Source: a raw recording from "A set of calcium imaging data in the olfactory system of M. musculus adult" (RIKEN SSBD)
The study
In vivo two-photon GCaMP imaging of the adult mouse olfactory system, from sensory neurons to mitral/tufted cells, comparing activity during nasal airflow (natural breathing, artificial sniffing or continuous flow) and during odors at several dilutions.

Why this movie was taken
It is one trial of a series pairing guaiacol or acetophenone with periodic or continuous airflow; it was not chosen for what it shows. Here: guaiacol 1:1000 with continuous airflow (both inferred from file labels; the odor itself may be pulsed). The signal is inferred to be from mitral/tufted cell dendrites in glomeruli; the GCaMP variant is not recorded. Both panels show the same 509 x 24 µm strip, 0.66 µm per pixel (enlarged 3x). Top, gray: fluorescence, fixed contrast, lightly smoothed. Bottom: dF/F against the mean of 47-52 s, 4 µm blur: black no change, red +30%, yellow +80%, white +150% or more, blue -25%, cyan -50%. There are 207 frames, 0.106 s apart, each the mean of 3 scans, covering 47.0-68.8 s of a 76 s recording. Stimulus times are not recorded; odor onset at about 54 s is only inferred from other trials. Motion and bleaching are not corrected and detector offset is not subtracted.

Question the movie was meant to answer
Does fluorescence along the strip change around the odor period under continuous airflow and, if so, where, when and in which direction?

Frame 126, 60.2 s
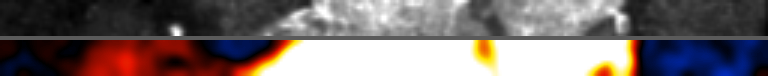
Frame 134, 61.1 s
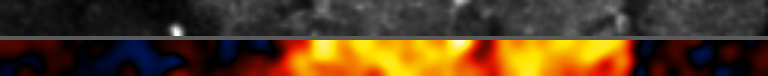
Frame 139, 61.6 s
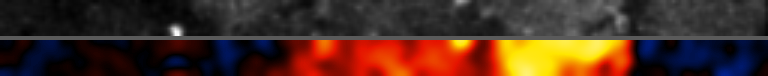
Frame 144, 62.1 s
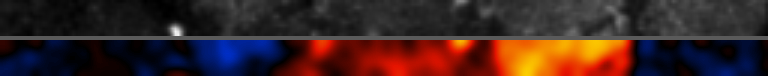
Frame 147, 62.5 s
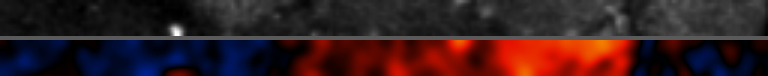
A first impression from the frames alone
One of two strongly driven glomeruli rebounds after the last odor pulse. Seen: after the last peak near 60.3 s both strong glomeruli fall to about 40-85% above their means by 61.1 s. The first responder then climbs to about 125% at 61.3 s while the middle glomerulus keeps falling. The border between them is sharp and landmarks hold still, so movement fits poorly. Known: so fast a rise in GCaMP signal needs new calcium entry. Inference: residual odor on a more sensitive receptor, post-inhibitory bursting, or an OFF response in this glomerulus's sensory axons. The notes report the same rebound in a repeat and no comparable one with acetophenone, so it depends on glomerulus and odor.

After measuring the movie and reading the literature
One glomerulus re-fires after guaiacol pulses end
In both of two guaiacol trials, and in none of four acetophenone trials, one of two strongly driven odor-processing units in a mouse's olfactory bulb lit up again about one second after the last odor pulse while its neighbour kept fading, but odor was not measured and a late whiff could still explain it.

What would decide the cause, odor concentration at the nose and imaging of the sensory axons, is missing from these files. What follows is a confirmed event with an untested cause.

Ten guaiacol pulses about 0.61 s apart strongly drive two neighbouring glomeruli; continuous airflow and the mitral/tufted identity of the signal are inferred from labels. When the pulses end both fade, but the one that reacted first lights up again. Its dF/F falls to 61% at 60.97 s and climbs to 129% at 61.28 s, while the middle glomerulus drops smoothly from 82% to 48%. The rise covers most of the imaged part of the glomerulus and stops at the dark gap. It occurs in 2 of 2 guaiacol trials, 1.035 and 1.08 s after the last pulse, and shifts with the pulse train. It occurs in this glomerulus in 0 of 4 acetophenone trials, although acetophenone drives it strongly. A fit that detects bumps of about 1% of a pulse finds none in the middle glomerulus. No measured motion, repeated frame or saturation explains it. Averaging three scans cannot make a rise lasting several frames, and the gray panel shows it without baseline division.

A rise this fast means new calcium entry (established knowledge), but not why. An OFF response, in the bulb circuit or in the sensory neurons, is my choice at about 45%. The first responder's estimated influx reaches zero before the rebound while its neighbour's does not, and the delay is not a multiple of the pulse period. That argument is weaker than it looks: after acetophenone the same glomerulus falls even faster and does not rebound, so a fast fall may simply be its habit.

A late whiff of guaiacol is almost as likely, at about 43%. This glomerulus responds 0.07-0.08 s before its neighbour, though it also leads with acetophenone. After guaiacol it fades more slowly than after acetophenone and stays mildly active for seconds, as lingering odor predicts. The whiff would have to restore about half a pulse's influx here and almost none next door. Acetophenone trials do not test the guaiacol line, and one has a weak bump at a similar delay in the middle glomerulus.

The nearest paper opened describes OFF responses in juxtaglomerular neurons; decrement-selective mitral/tufted cells and rebound in tufted cells are also in print. What is left as new is one glomerulus with a strong ON response and a delayed second rise that its neighbour lacks, in two trials of apparently one animal. The source paper could not be read and may plot it.

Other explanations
1. Late whiff or lingering guaiacol from the delivery line, sensed by a more sensitive receptor: about 43%. For: time-locked; the first responder leads the middle one by 0.07-0.08 s at onset and in frame 73 was at +291% against +25%; slower fall than after acetophenone and raised activity for seconds afterwards; the acetophenone trials do not test the guaiacol line; a weak bump at a similar delay in acetophenone trial 9 could be a similar delivery event. Against: needs about half a pulse's influx here and under about 1% of a pulse response in the middle one; not at a pulse-period multiple. The early onset also occurs with acetophenone (0.06-0.08 s), so it is not evidence specific to guaiacol. Steadily falling odor with a simple monotonic response cannot give a second rise; a distinct second whiff can.
2. Non-monotonic dose response of the sensory neurons (block at high dose, firing again as odor clears): counted within the OFF family; not separable here.
3. Mechanical or airflow switching transient: about 5%. All regions followed airflow in periodic trials, but the acetophenone trials, presumably with the same switch, lack the rebound here.
4. Spontaneous burst: about 4%. Two coincidences at 1.035 and 1.08 s would be needed.
5. Motion, focus, averaging, excerpting or display: about 3%. One glomerulus rises while its neighbour falls smoothly; averaging 3 scans cannot create a rise lasting several frames, and it is present in the gray panel without baseline division.

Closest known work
Nearest: PMC3578271 (passages opened), juxtaglomerular neurons in the mouse bulb with OFF calcium responses whose latency follows odor duration. Same: calcium rise at odor offset. Left as new: the rise is in the imaged dendrites of a glomerulus that is also strongly ON, about 1 s after a pulse train, absent from a similarly driven neighbour.
PMC6397952 (passages opened): some M/T cells respond to concentration decrements, likened to retinal OFF. Differs: spikes per sniff, not a delayed glomerular rebound.
PMC8127944 (passages opened): includes 1 s after the plume because inhibition is reported (Cavarretta 2018, not opened) to induce excitatory rebound in tufted cells. Differs: used as an analysis window.
PMC3610170 (passages opened): M/T glomeruli in awake mice show apparent offset responses from sniff bursts. Differs: nasal airflow here is inferred to be artificial and continuous.
PMC8059884 (passages opened): glomerulus- and odor-specific glutamate dynamics on M/T dendrites, with slow return after offset; no rebound in the passages read.
PMC4219419, PMC8578712, PMC8275716, PMC6597857, PMC6045664, PMC4585128 (passages searched only): nothing matching.

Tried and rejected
Motion: slow sub-micron drift only; a first script failed and was redone at whole-pixel resolution. Repeated frames: none. Saturation and baseline division: seen also in the gray panel. Hidden rebound in the middle glomerulus: none, with injection control. Airflow transient: absent here in acetophenone trials. Continuation of the pulse rhythm: delay does not fit. The later bumps (61.9, 62.8 s) do not align between trials and are not claimed. Pre-rebound silence as proof of an OFF response: dropped, because the same glomerulus falls faster still after acetophenone without rebounding.

